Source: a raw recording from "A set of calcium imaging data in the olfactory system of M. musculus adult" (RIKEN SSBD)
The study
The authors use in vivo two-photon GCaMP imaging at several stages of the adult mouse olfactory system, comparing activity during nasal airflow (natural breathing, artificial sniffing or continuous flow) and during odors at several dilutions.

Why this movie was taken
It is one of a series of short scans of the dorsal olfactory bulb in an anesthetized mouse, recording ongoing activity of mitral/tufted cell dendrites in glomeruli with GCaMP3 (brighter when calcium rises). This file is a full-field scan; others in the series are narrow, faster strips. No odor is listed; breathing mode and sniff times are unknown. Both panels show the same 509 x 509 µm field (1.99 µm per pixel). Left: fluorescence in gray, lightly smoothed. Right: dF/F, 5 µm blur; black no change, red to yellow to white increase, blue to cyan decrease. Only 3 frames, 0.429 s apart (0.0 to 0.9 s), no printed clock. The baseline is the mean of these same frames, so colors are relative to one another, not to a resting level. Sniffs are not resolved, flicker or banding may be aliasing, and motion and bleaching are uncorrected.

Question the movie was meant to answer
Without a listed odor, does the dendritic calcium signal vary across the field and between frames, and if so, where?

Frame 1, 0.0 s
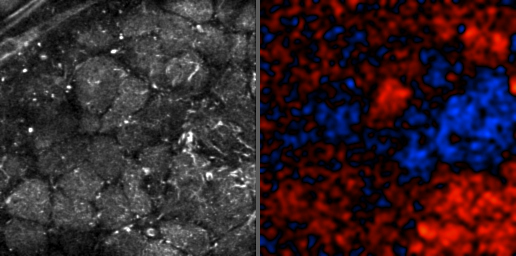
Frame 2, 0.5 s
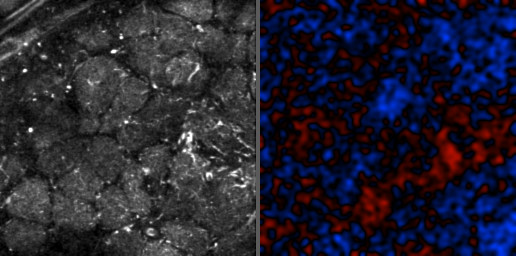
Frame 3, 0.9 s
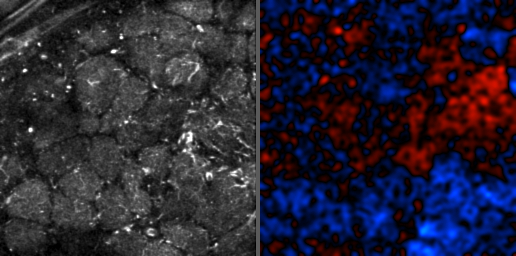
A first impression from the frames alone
High and low calcium zones step toward earlier scan lines, as one breathing-rate rhythm beating against the frame rate would predict. Seen: the main high zone lies on late lines at 0.0 s, near mid-field at 0.5 s and slightly earlier than mid-field at 0.9 s. At 0.0 s a second high zone lies on early lines, roughly 0.7 of a field away. The low zone moves from mid-field to early lines, and a second low opens on the latest lines. The weak patch near the touching pair shares lines with the territory and its low-to-high sign. Arithmetic: taking the 2.8 Hz of the companion strips from my notes and a 0.429 s frame, each frame samples about 0.07 s later in the cycle. The same phase should therefore move about one sixth of the field (roughly 85 µm) earlier per frame, with bands about 0.8 of a field apart. My eye estimates fit in direction and roughly in size. Inference: most broad zones may be one near-synchronous tuft rhythm read at different phases. If so, the frames hold a usable phase record, and the glomeruli that break it are the real local signals. Three frames and a baseline made from them make this fit weak.

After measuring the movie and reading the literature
Moving activity bands fit breathing-rate rhythm, slow scan
In one three-frame movie, zones that seem to march across the right half of a mouse olfactory bulb image are best explained by a known rhythm of about 2.8 per second, probably breathing, caught at different moments by a slow laser sweep, not by activity travelling through tissue.

The tests that would settle this cannot be run: no second full field, no changed frame period or rotation, and no breathing trace. What follows rests on three frames of one movie and three companion strips.

In an anesthetized mouse with no odor listed, broad zones of mitral/tufted dendrites brighten and dim by several percent. The reader saw them step toward earlier scan lines and proposed one breathing-rate rhythm read at different phases. The stepping is there on the right: the main high lies near 405-465, 298 and 224 µm in the three frames, with negligible lateral shifts.

All three strips carry a rhythm of 2.76-2.80 Hz, and their rhythmic blocks are nearly in step. Scanned line by line over 0.429 s, such a rhythm should advance 1.19 cycles down the field. A fit free to choose its frequency chose 2.8 Hz on the right and explained 80% of variance (p = 0.004 against scrambled data). All 4 right column bands peak at 2.6-3.0 Hz, and 29 of 32 right tiles share a phase after line-time correction, against 20 without it and 12 with time reversed.

Several results go the other way. On the left only 1 of 4 bands peaks near 2.8 Hz and 18 of 32 tiles share the phase; over the whole field correction hardly helps, 47 of 64 against 44. One conservative null gave p = 0.09, and the whole-field maximum p = 0.064. Strips re-sampled as slow scans recovered the frequency in only 28.6% of 189 starts, and local ones never with so good a fit. I therefore claim the explanation for the right half only, at about 80%.

The moving pattern is what raster timing plus a three-frame baseline could produce by themselves from a rhythm that does not move. Averaging also altered step sizes. The underlying brightening is probably calcium locked to breathing, but both cause and source are untested; focus motion is not excluded. The nearest paper opened, PMC7378796, shows odor-free locking and gives 2-4 Hz anesthetized breathing. Another, PMC6597857, found clean-air responses rare.

The reader's last step fails. Places that break the rhythm are not thereby local signals: 13.6% of strong pixels are beyond 90°, and 12.8% of strip samples reduced to three points are too. One glomerulus, 107° off, is only a lead.

Nothing biologically new is left; the dataset's notes already warn of aliasing.

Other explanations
1. Slow local changes in separate glomerular groups that happen to line up with scan rows: about 15%. For: three frames cannot separate time from place, the right side holds distinct anatomical groups, and the left half does not clearly follow the model. Against: frequency and row slope agree with the strips, with a large row/column asymmetry.

2. A real wave along the slow axis: about 2%. Against: scan time alone accounts for the slope, and strips are nearly synchronous along their length. Travel along the slow axis itself is not tested.

3. Laser or detector banding: about 1%. Against: amplitude is 3.5 times lower on the left of the same lines.

4. Breathing motion, including focus, as a contributor: about 10%, not exclusive with the main explanation. For: strips show a tiny fast-axis shift peaking near 2.8 Hz (SD 0.06-0.07 px, about 0.05 µm), and in the upper-right group bright processes follow a different course from neuropil. Against: main-movie shifts are negligible, and in the lower-right group and the territory neuropil varies more in dF/F than bright processes. Axial motion is not excluded.

5. Bleaching or scan-onset decay, as a contributor: alone it explains 7.5% (5.5% on the right; 13.5% on the left, about as much as the sinusoid's 14% there). Strips drop 4-9% from onset.

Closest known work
Nearest: PMC7378796 (passages opened). Two-photon GCaMP6f in anesthetized mice; nerve terminals and mitral/tufted cells lock to sniffing without odor; anesthetized breathing is given as 2-4 Hz, so 2.8 Hz fits. Different: 30 Hz resonant scanning with a measured sniff, and no scan-line aliasing in the passages read.

PMC3610170 (passages opened): GCaMP2 in mitral/tufted cells; the whole-bulb signal follows respiration, and rapid sniffing raises fluorescence in clean air. Different: whole-bulb camera imaging, and slower anesthetized breathing (mean 0.79 Hz), which does not match 2.8 Hz.

PMC6597857 (passages opened): responses to clean-air inhalation were rare (22 of 231 superficial tufted cells, 0 of 89 mitral cells), which sits against widespread odor-free locking. Different: somata, 0.25 Hz artificial inhalation.

Line-timing literature (titles and abstracts only, not opened, e.g. PMC6201912): intraframe timing used for motion correction in retinal imaging.

Left as new: only this example of the aliasing, which follows from raster timing. No biology is new.

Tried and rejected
- Registering the strips to this field to compare phase glomerulus by glomerulus: best correlations 0.30-0.38, close to competing positions and flips, so none accepted. The strips are not shown to be the same animal.
- A joint phase-scramble null (p = 0.09) keeps between-frame phase and thus part of the effect; reported as a result against.
- Deviant places as 'real local signals': 13.6% of strong pixels lie beyond 90°, but real strip blocks sampled with three frames give 12.8%, although at most 4.3% of rhythmic blocks deviate over whole strips. Rejected as a general rule.
- One rhythm over the whole field: rejected as a claim, because 3 of 4 leftmost bands have no peak near 2.8 Hz and only 18 of 32 left tiles share the phase.
- Nine hand-placed regions: 6 of 9 within 60° of the common phase; replaced by the grid of 64 tiles.

